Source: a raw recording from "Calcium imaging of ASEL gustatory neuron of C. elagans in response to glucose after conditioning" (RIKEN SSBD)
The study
Adult worms with the FRET calcium indicator YC2.60 in ASEL were fed overnight on NaCl-free plates with 100 mM glucose (conditioned) or none (naive), then imaged in a microfluidic device while glucose at the nose was stepped. Groups are naive wild type, conditioned wild type and conditioned unc-13(e51), a mutant defective in synaptic transmission.

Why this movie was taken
It is one recording of many, made to compare these groups; this animal is conditioned wild type. Panels show the same field of the head: left CFP, middle YFP (shared grey scale), right YFP/CFP ratio, blue (1.6 or less, lower calcium) through cyan, green and yellow to red (4.6 or more, higher calcium), with brightness following total fluorescence. There are 241 frames, mean 0.546 s apart, about 131 s; 0.4 µm per pixel. Glucose starts at 15 mM, drops to 0 mM at about frame 101 (55 s) and returns to 15 mM at about frame 201 (109 s); switch frames are inferred. Images are background-subtracted and smoothed, without motion, bleaching or bleed-through correction. Movement and focus change brightness; colour at dim edges or in autofluorescent tissue is not a calcium readout. No label marks which bright body is the ASEL cell body.

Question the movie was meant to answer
Does the YFP/CFP ratio in ASEL change when glucose is removed or returned in a conditioned worm, and if so when and in which direction?

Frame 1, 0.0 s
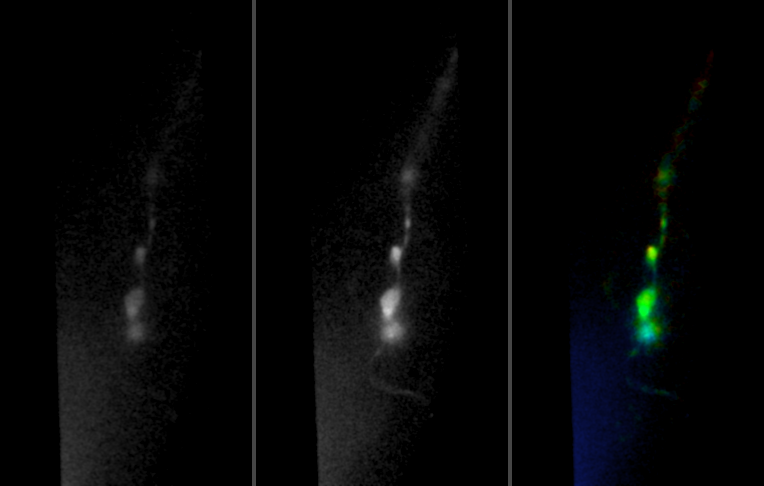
The system is ASEL, the left ASE taste neuron of *C. elegans*, held in a worm's head with glucose at the nose. ASEL's ciliated dendrite samples the fluid through the amphid pore, its cell body sits near the nerve ring, and its axon synapses there onto interneurons that steer chemotaxis. In other work, ASEL depolarises when NaCl rises, and calcium entry follows; whether glucose acts directly on its cilium or through other neurons is what the unc-13 group helps to test. YC2.60 binds calcium through calmodulin, which increases energy transfer from CFP to YFP, so a higher ratio means more calcium.

This worm fed overnight with glucose and without NaCl, so experience may have changed how ASEL or its inputs treat glucose steps. The test is removal, then return.

Now, in 15 mM glucose, the neuron is at its starting level. A thin dendrite runs back from the nose to a small bright body and two larger, touching ones, and a faint process, probably axon, curves behind them. The front large body has a mid-range ratio, the rear one a lower ratio, and the small one slightly higher. Which is ASEL's soma is uncertain; the front large one is a reasonable candidate. One frame cannot show whether this baseline is steady. The broad low-ratio haze behind is probably autofluorescent tissue.

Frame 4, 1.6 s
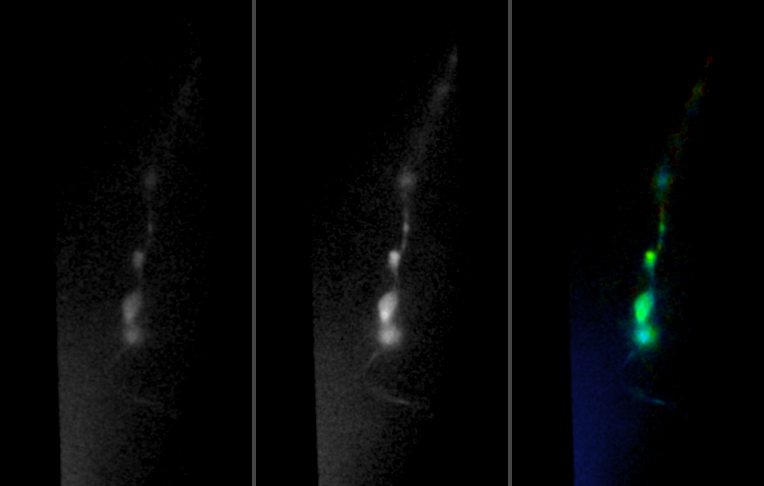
With glucose still at 15 mM, the baseline is drifting slightly downward rather than responding to a step. The ratio slips from about 3.1 to 2.8 in the front large body, the soma candidate, and falls a little in the small body ahead of it, which loses its higher-ratio edge. The rear body stays lowest and changes little.

A modest fall in resting calcium is possible, for example if ASEL is relaxing after being loaded into the device or after the light came on. Fast bleaching of YFP could also lower the ratio with no calcium change, but YFP in the front body holds steady here while CFP brightens by about a tenth, so YFP loss is not the cause. The head also shifts back by a micron or two and the processes behind the bodies change focus, so movement may contribute. These 1.6 s cannot separate calcium from movement, but the pre-step baseline should not be assumed flat: glucose removal must be judged against the level just before it.

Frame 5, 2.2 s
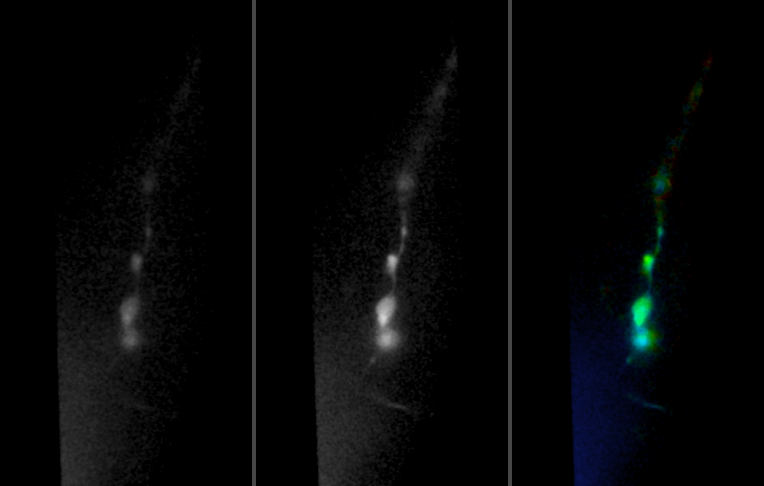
ASEL shows no clear calcium change over this half second; glucose is still 15 mM, so no sensory step is expected. The front large body, still only a candidate soma, keeps about the same mid-range ratio, and the small body ahead of it stays slightly higher. The downward drift suggested earlier therefore does not clearly continue.

What does change is the position of the head: the chain of bodies and the dendrite slide backward together by a micron or two, probably through muscle activity or slight slippage in the channel. The rear body now has a lower-ratio centre and a higher-ratio rim on one side. Calcium would be expected to spread through a cell body this small rather than persist as a one-sided rim, so imperfect overlap of CFP and YFP during movement is more likely. A bead on the dendrite also reads lower, but it is too thin and dim to show a local calcium fall.

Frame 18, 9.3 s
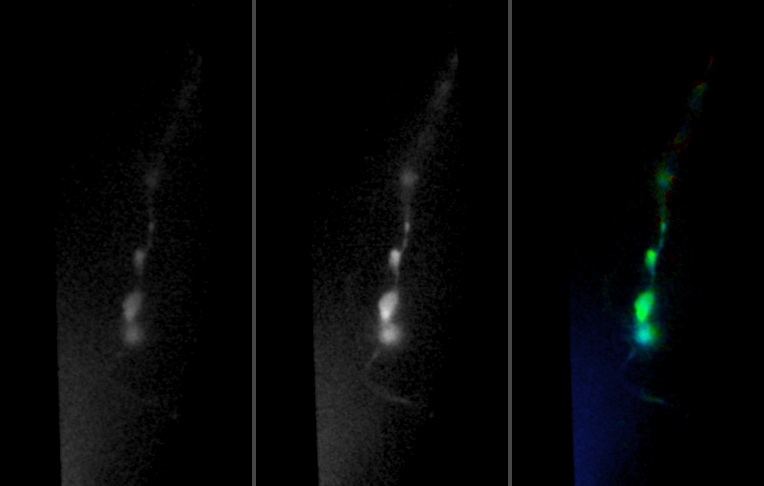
ASEL's resting calcium fluctuates slightly, if at all, with glucose still at 15 mM. The front large body has a somewhat higher ratio from 3.3 s through about 8 s than at 2.2 s, then eases back by 9.3 s. The rear body brightens in ratio briefly near 7 s, yet stays lower overall. Such a small, reversible change without a stimulus could be spontaneous activity, but focus or CFP-YFP overlap could produce it too, especially as several bodies vary together. The early fall did not continue, which is further evidence against fast bleaching.

The head slides forward by a micron or two near the end, undoing the earlier backward shift. The thin process now looks continuous from the rear body to the curved segment, as an axon heading toward the nerve ring would. This makes the rear body a soma candidate as well, although the process could simply pass over or under it.

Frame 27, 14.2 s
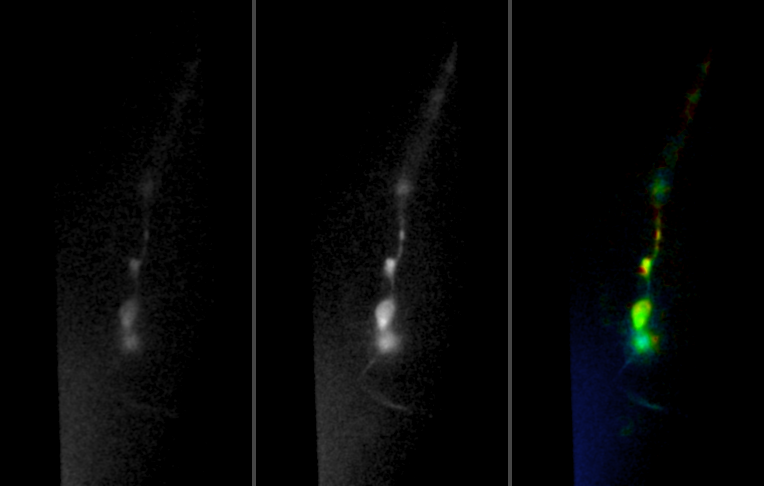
ASEL probably undergoes a spontaneous calcium rise here, since glucose is still 15 mM. The ratio in the front large body and the small body ahead of it first dips, reaching a low near 10.9 s. It then climbs within about 2 s to well above the 9.3 s level and stays high at 14.2 s. A bead on the dendrite rises too, though it is dim. CFP falls in the front body while YFP holds up better, as increased energy transfer would produce.

The climb is mostly complete before the head slides back a few microns at the end, so sliding alone does not explain it; a focus change still could. The high-ratio edges on the small and rear bodies at 14.2 s are probably CFP-YFP mismatch from that slide.

The rear body's centre rises little, which favours the front body as ASEL's soma. Depolarisation could arise in ASEL itself or from synaptic or neuropeptide input. This resting activity means a later glucose response must exceed such swings.

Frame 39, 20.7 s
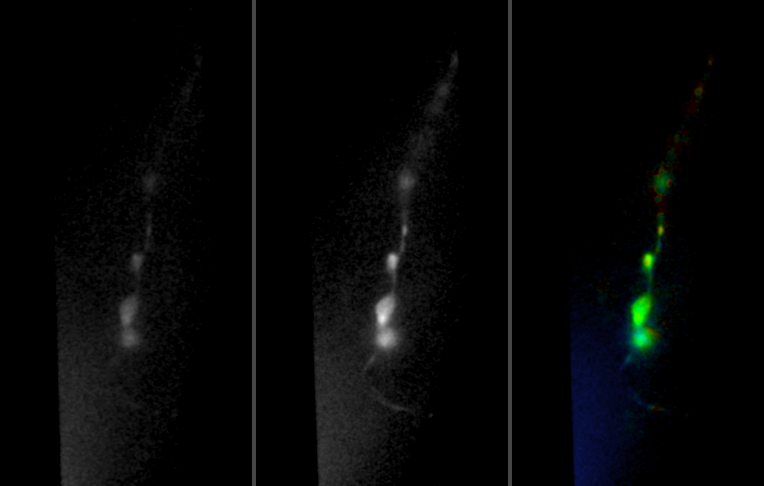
ASEL's apparent calcium elevation peaks and partly relaxes, with glucose still at 15 mM. The ratio reaches a maximum near 15.8 s in the front body and 16.4 s in the small body ahead of it, falls to a brief low near 19.1 s, rebounds at 19.6 s and is lower again at 20.7 s. In a real transient, voltage-gated channels closing while pumps and buffers clear calcium would give the slower decline.

The rebound is brief, but in the front body CFP dims as YFP brightens and then both reverse while the head shifts by well under a micron, so a short burst of calcium entry is possible. It is only a few times the frame-to-frame scatter, and the small body shows a one-sided high-ratio rim at 16.4 and 19.6 s, as CFP-YFP mismatch would produce. By 20.7 s the curved process has lost focus, so focus may also contribute.

The rear body's ratio rises and falls with the others, so its weak rise earlier is poorer evidence for the front body as soma than I suggested. Shared movement, overlapping light or coordinated activity could all explain this.

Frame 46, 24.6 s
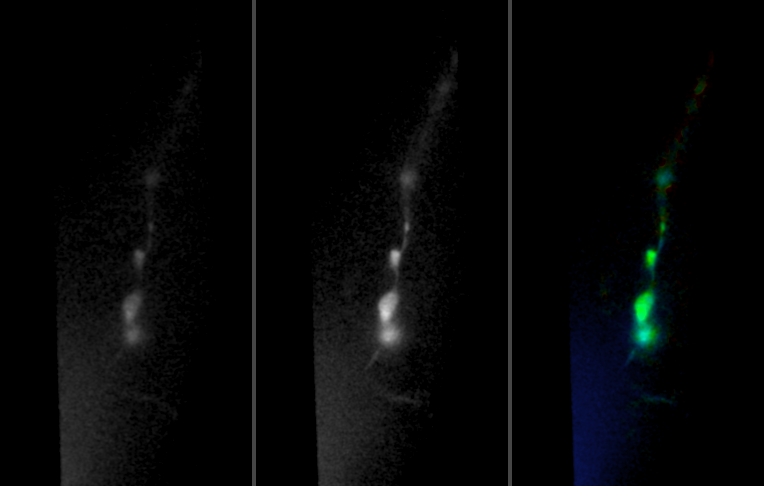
ASEL's apparent calcium elevation subsides here, with glucose still at 15 mM. The ratio in the front body holds until about 22.4 s, then falls over about 2 s to below its 20.7 s level. CFP is slightly brighter in that body at 24.6 s while YFP is not, as expected when YC2.60 releases calcium and energy transfer drops. Pumps and exchangers probably clear the calcium as entry declines.

About half of this fall comes before the head slips forward by 2–3 µm between 23.5 and 24.6 s, and the rest comes with the slip. The whole elevation also largely coincides with the time the head sat 2 µm or so farther back, although it began before that shift. ASEL activity may therefore accompany head movement, or a changed focal plane may have raised the ratio; the curved process does change focus.

The small body's one-sided high-ratio rim at 21.8 s is gone by 22.9 s, so it is probably CFP-YFP mismatch. The rear body and dendrite also decline, so the soma remains unidentified.

If real, this was a slow spontaneous excursion lasting over 10 s; a single slow change after glucose removal would be weak evidence of a response.

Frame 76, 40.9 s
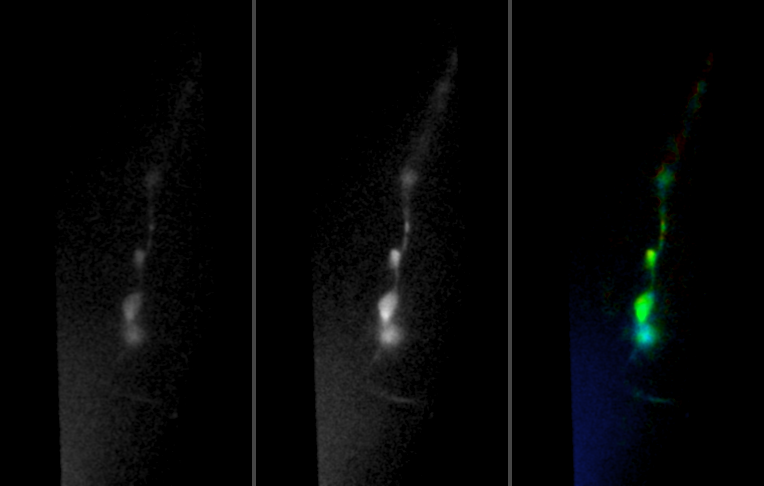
ASEL's calcium probably keeps fluctuating around a moderate resting level, with glucose still at 15 mM. The front body's ratio falls further to a low near 26–27 s, recovers by 30.0 s, dips near 33.5 s, rises to about 37.5 s, dips again near 39 s and has recovered by 40.9 s. The small body ahead of it broadly follows the same sequence. Intermittent calcium entry, countered by pumps, could produce such swings. The head is almost still through the 33–38 s part, so slipping does not explain it, but focus changes remain possible because the curved process fades and reappears.

The rear body behaves differently: its centre stays low and does not share the clear recovery at 30.0 s. One focus or illumination change affecting everything equally is therefore less likely, and the front and small bodies may belong to one cell, with the rear body another cell or more contaminated by background light. This modestly restores the front body as soma candidate.

The front ratio ends about where it was at 24.6 s, so bleaching has not imposed a steady fall. These swings span roughly 2.7 to 3.1, and a response to glucose removal must exceed them.

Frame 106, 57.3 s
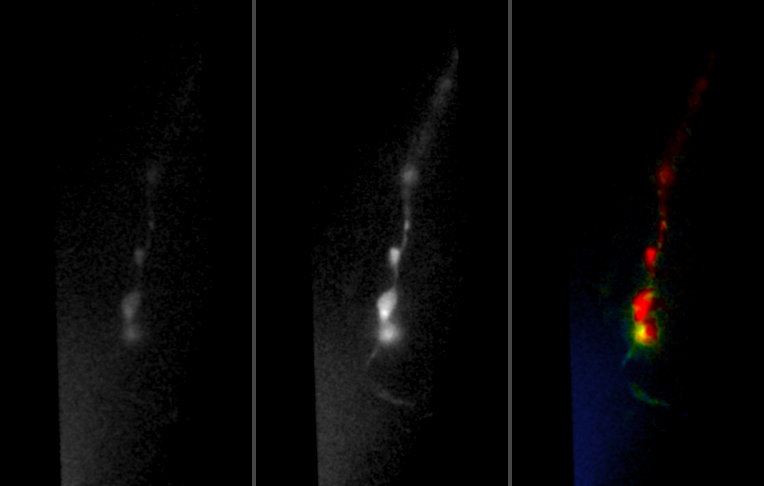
ASEL responds strongly to glucose removal, with a large calcium rise. With 15 mM glucose, the front body's ratio dips near 45–47 s, climbs to about 3.45 at 50.2 s and has eased to 2.9 by 54.1 s, so the neuron is not already climbing when the step comes. It is 3.2 at the inferred switch and 4.0 one frame later, and reaches 4.7 by 57.3 s, with most of the rise inside the first second or so. The small body and dendrite reach the top of the scale, far beyond the earlier swings. CFP falls by about a quarter while YFP rises, the opposite changes expected from greater energy transfer. The tissue haze stays low and the head barely moves, so illumination or motion cannot easily explain it.

Depolarisation probably opened voltage-gated calcium channels along the neuron. In NaCl responses, cyclic-GMP-gated channels in ASEL's cilium start the depolarisation and the L-type channel EGL-19, present in dendrite, soma and axon, regenerates it (PMC6401061); glucose removal may use the same machinery. The drive could be glucose sensing in ASEL or synaptic or peptide input; this movie cannot distinguish them, nor exclude osmotic or flow effects of the switch.

The rear body rises strongly too, reaching half its rise about half a second after the front body, weakening my idea that it was mostly background. Its uneven ratio probably reflects CFP-YFP mismatch or overlapping light, and the soma remains unidentified.

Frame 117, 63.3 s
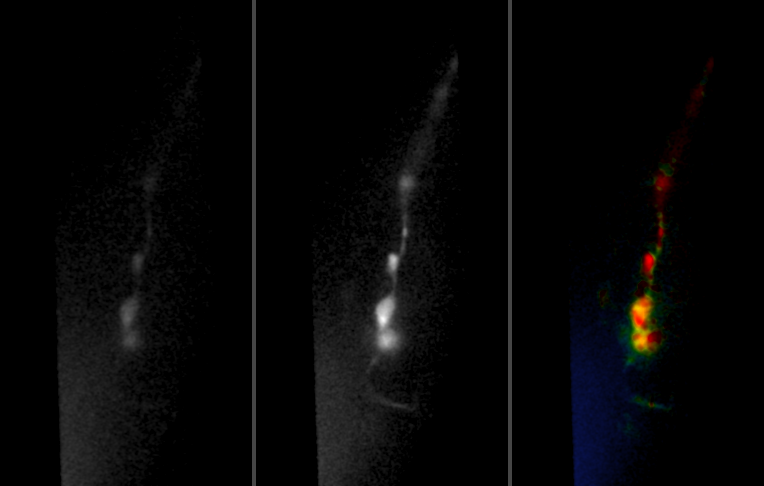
ASEL's calcium response passes its peak and begins to relax while glucose stays at 0 mM. The front body peaks near 58.4 s, remains near the top of the scale to about 59.5 s, drops by 60.0 s, then wavers at a lower but still high ratio to 63.3 s, well above its pre-removal level. The rear body peaks near 59 s and then declines unevenly, supporting coordinated activity.

The fall begins before most of the backward head slide, which comes after 62.2 s, so motion is not its main cause. Probably calcium entry weakens through channel inactivation or sensory adaptation while pumps clear calcium, leaving some sustained entry. Slow calcium release from YC2.60 could also prolong the elevation.

The small body stays at the scale's ceiling, which could hide its decline, so it does not prove slower clearance there. The dim curved process also rises: averaged over the response, its YFP brightens by about a quarter with no matching CFP gain. If it is ASEL's axon, calcium entry reaches the output end of the cell, as expected if depolarisation opens channels there too; its dim signal and changing focus leave the size of that rise uncertain.

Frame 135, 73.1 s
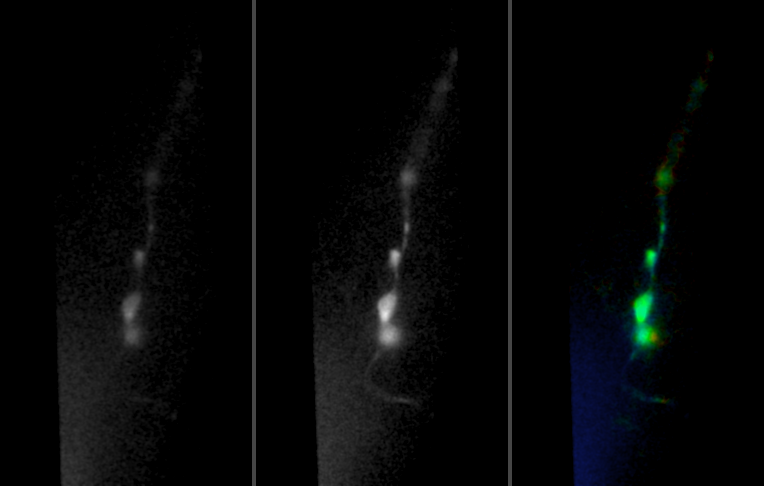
ASEL's first calcium elevation after glucose removal now ends, although glucose is still 0 mM, so the neuron does not hold this elevation for the whole absence. The decline is not smooth. The front body's ratio rises slightly to 65.0 s, dips by 66.6 s, partly recovers by 68.2 s and holds to 69.9 s, then falls within about 3 s to 2.8, below the level just before removal and near the low end of the earlier swings. CFP brightens while YFP dims, as expected when YC2.60 releases calcium.

Adaptation or fading input probably lets the neuron repolarise, closing calcium channels while pumps clear the remainder. The intermediate rebound could be renewed calcium entry, but focus changes could contribute. The final fall involves the dendrite and all three bodies with only a slight forward head shift and little change in tissue haze, so motion is an unlikely main cause.

The small body leaves the ceiling and follows the same dip, rebound and fall, supporting shared activity. This quick final drop weakens my suggestion that slow release from the reporter prolonged the elevation. Whether the neuron stays low without glucose is not yet shown.

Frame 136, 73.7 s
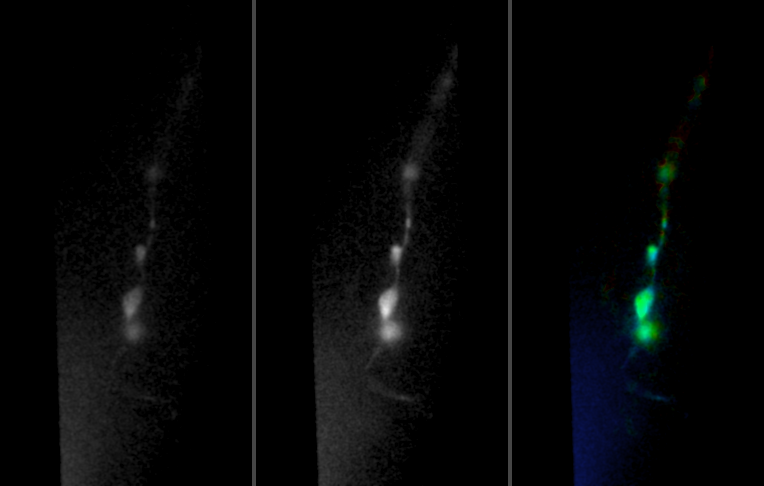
ASEL's fast calcium decline has levelled off a little below the pre-removal level, with glucose still at 0 mM. The front body's centre keeps essentially the same mid-range ratio over this half second, and its CFP and YFP show no clear opposite change. Calcium entry and clearance are probably close to balance again, although one frame interval cannot show whether this level will hold or sink further.

The small body now reads lower along one side, and the front body has a slightly lower edge on that same side, while the rear body's high-ratio rim weakens. The head also slides forward by a micron or two, so these one-sided changes fit altered CFP-YFP overlap better than calcium differences within such small compartments. The dendrite's mixed high and low patches probably have the same origin, made worse by its dim signal, so they are not evidence of local calcium entry or a travelling signal.

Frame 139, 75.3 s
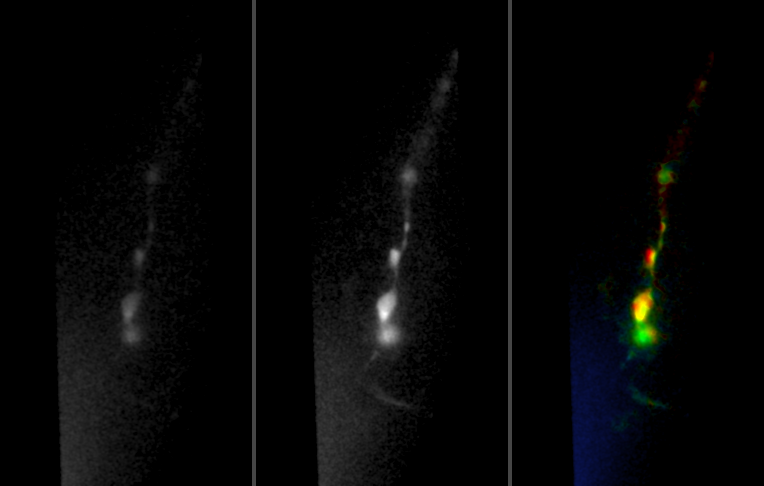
ASEL's calcium climbs again although glucose is still 0 mM, so this second rise has no new step to trigger it. Over about 1.6 s the front body's ratio rises in every frame, from 2.75 to 3.9, short of the first peak. The small body and dendrite rise with it. CFP dims while YFP brightens, as increased energy transfer would produce, and the tissue haze stays low. The head slips back between 1 and 2 µm, but the front body's centre rises throughout, so motion alone is an unlikely cause. The small body's very high ratio along one side is probably partly CFP-YFP mismatch.

Renewed depolarisation has probably reopened calcium channels, through ASEL's own excitability or recurrent synaptic or peptide input. The rear body's centre rises only modestly so far, as it did in lagging slightly behind the front body at removal.

The levelling at 73.7 s now looks like a trough: removal may be followed by repeated calcium rises, or by one long raised state that is briefly interrupted, though spontaneous activity remains possible.

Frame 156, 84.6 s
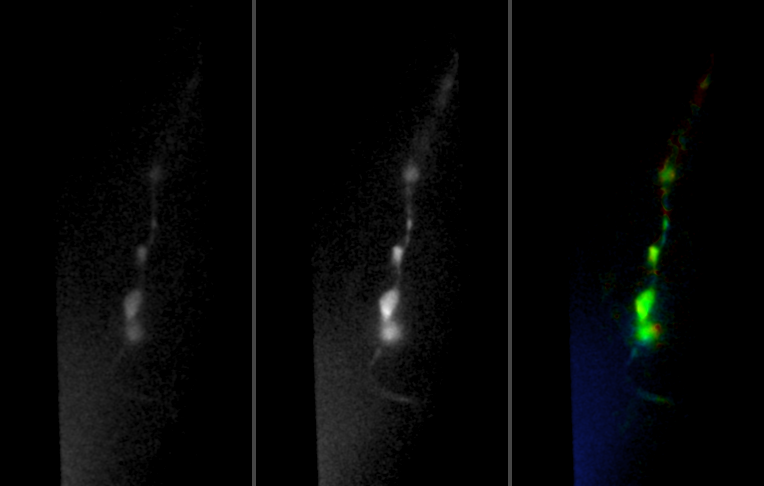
ASEL completes a second calcium elevation with glucose still at 0 mM. The front body's ratio climbs further to 77.0 s and stays near the top of the scale through about 79.7 s. It eases slightly by 81.3 s, holds to 83.0 s, then drops to mid-range by 84.6 s. CFP brightens in that last step while YFP dims, as calcium release from YC2.60 predicts. The small body and dendrite fall too.

Like the first response, this one is a high shoulder with an abrupt end, which suggests sustained depolarisation that switches off, rather than slow clearance alone. ASEL can do this in other work: recordings show all-or-none, regenerative depolarisation that lasts as long as a NaCl stimulus, dependent on EGL-19 calcium channels (PMC6401061). Whether such a state switches on and off here is a guess; fluctuating input would also fit.

The rear body clearly joins the rise by 77.0 s, reaching half its height about a second after the front body, so its modest response at 75.3 s was a lag or an overlap effect. The final drop coincides with a slight forward head shift, as several earlier falls did, so ASEL activity may be linked to head movement, or focus may exaggerate these swings.

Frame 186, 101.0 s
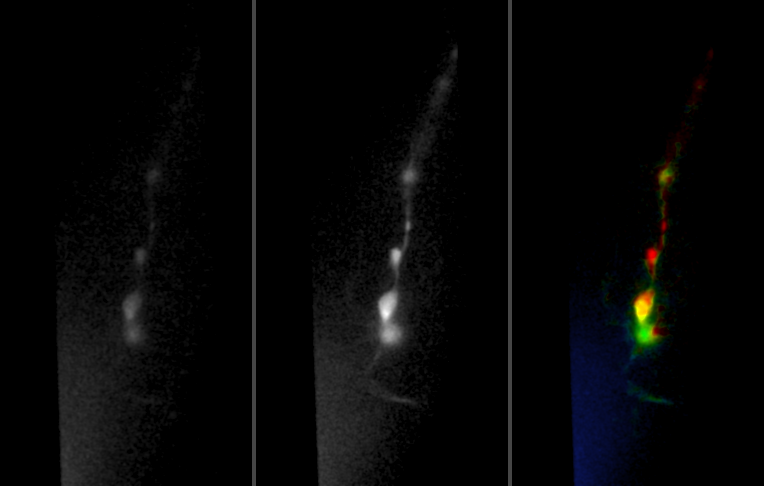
ASEL keeps returning to large calcium elevations with glucose held at 0 mM, so removal has apparently moved it into a raised, unstable state rather than triggering one transient. The front body's ratio is near the top of the scale by 87.3 s, eases by 90.1 s and falls to a trough of 2.6 at 93.9 s, as low as its lowest values before removal. It is high again within about 2 s and stays so to 101.0 s. The small body and dendrite follow each reversal. CFP is dimmer at 101.0 s than at 84.6 s while YFP is brighter, as increased energy transfer predicts.

Alternating channel opening and repolarisation in ASEL could produce this, as could rhythmic synaptic or peptide input, or a tonic drive that is intermittently interrupted. The ratio spends most of this period above anything seen before removal, which favours a lasting effect of removal, though spontaneous activity could have grown over time. The head barely moves across these swings, weakening my suggested link to head movement.

The rear body again rises less and later. With glucose due back at about 109 s, ASEL is elevated and unsteady, so a fall after return could be just another cycle ending.

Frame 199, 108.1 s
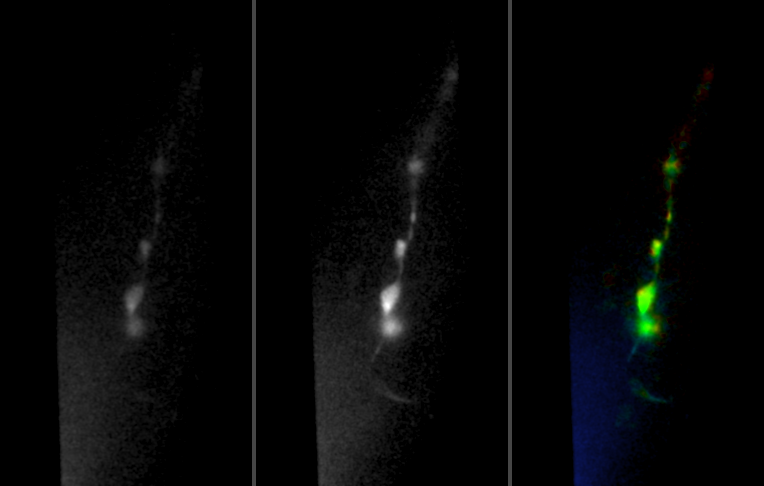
ASEL's fourth large calcium elevation, counting the shorter one near 87 s, subsides before the inferred glucose return at about 109 s, so this fall cannot be attributed to that step unless the switch came several seconds early. The front body's ratio reaches about 4.2 near 102 s, then declines unevenly to 3.4 by 108.1 s. The small body leaves the top of the scale and the dendrite falls too, while CFP in the front body ends brighter, as calcium release from YC2.60 predicts.

This decline takes about 6 s, unlike the abrupt ends of the first two elevations, which weakens my plateau-switching idea. Gradually fading input or channel inactivation, with pumps clearing calcium, would fit better.

Most of the fall precedes a forward head shift of 2–3 µm in the last second, so motion is not its main cause. The rear body's centre changes less, again a weaker or more contaminated signal. ASEL thus meets the return from an already falling level, still slightly above its average before removal, so only a further drop or a clear interruption of its cycling would suggest a response.

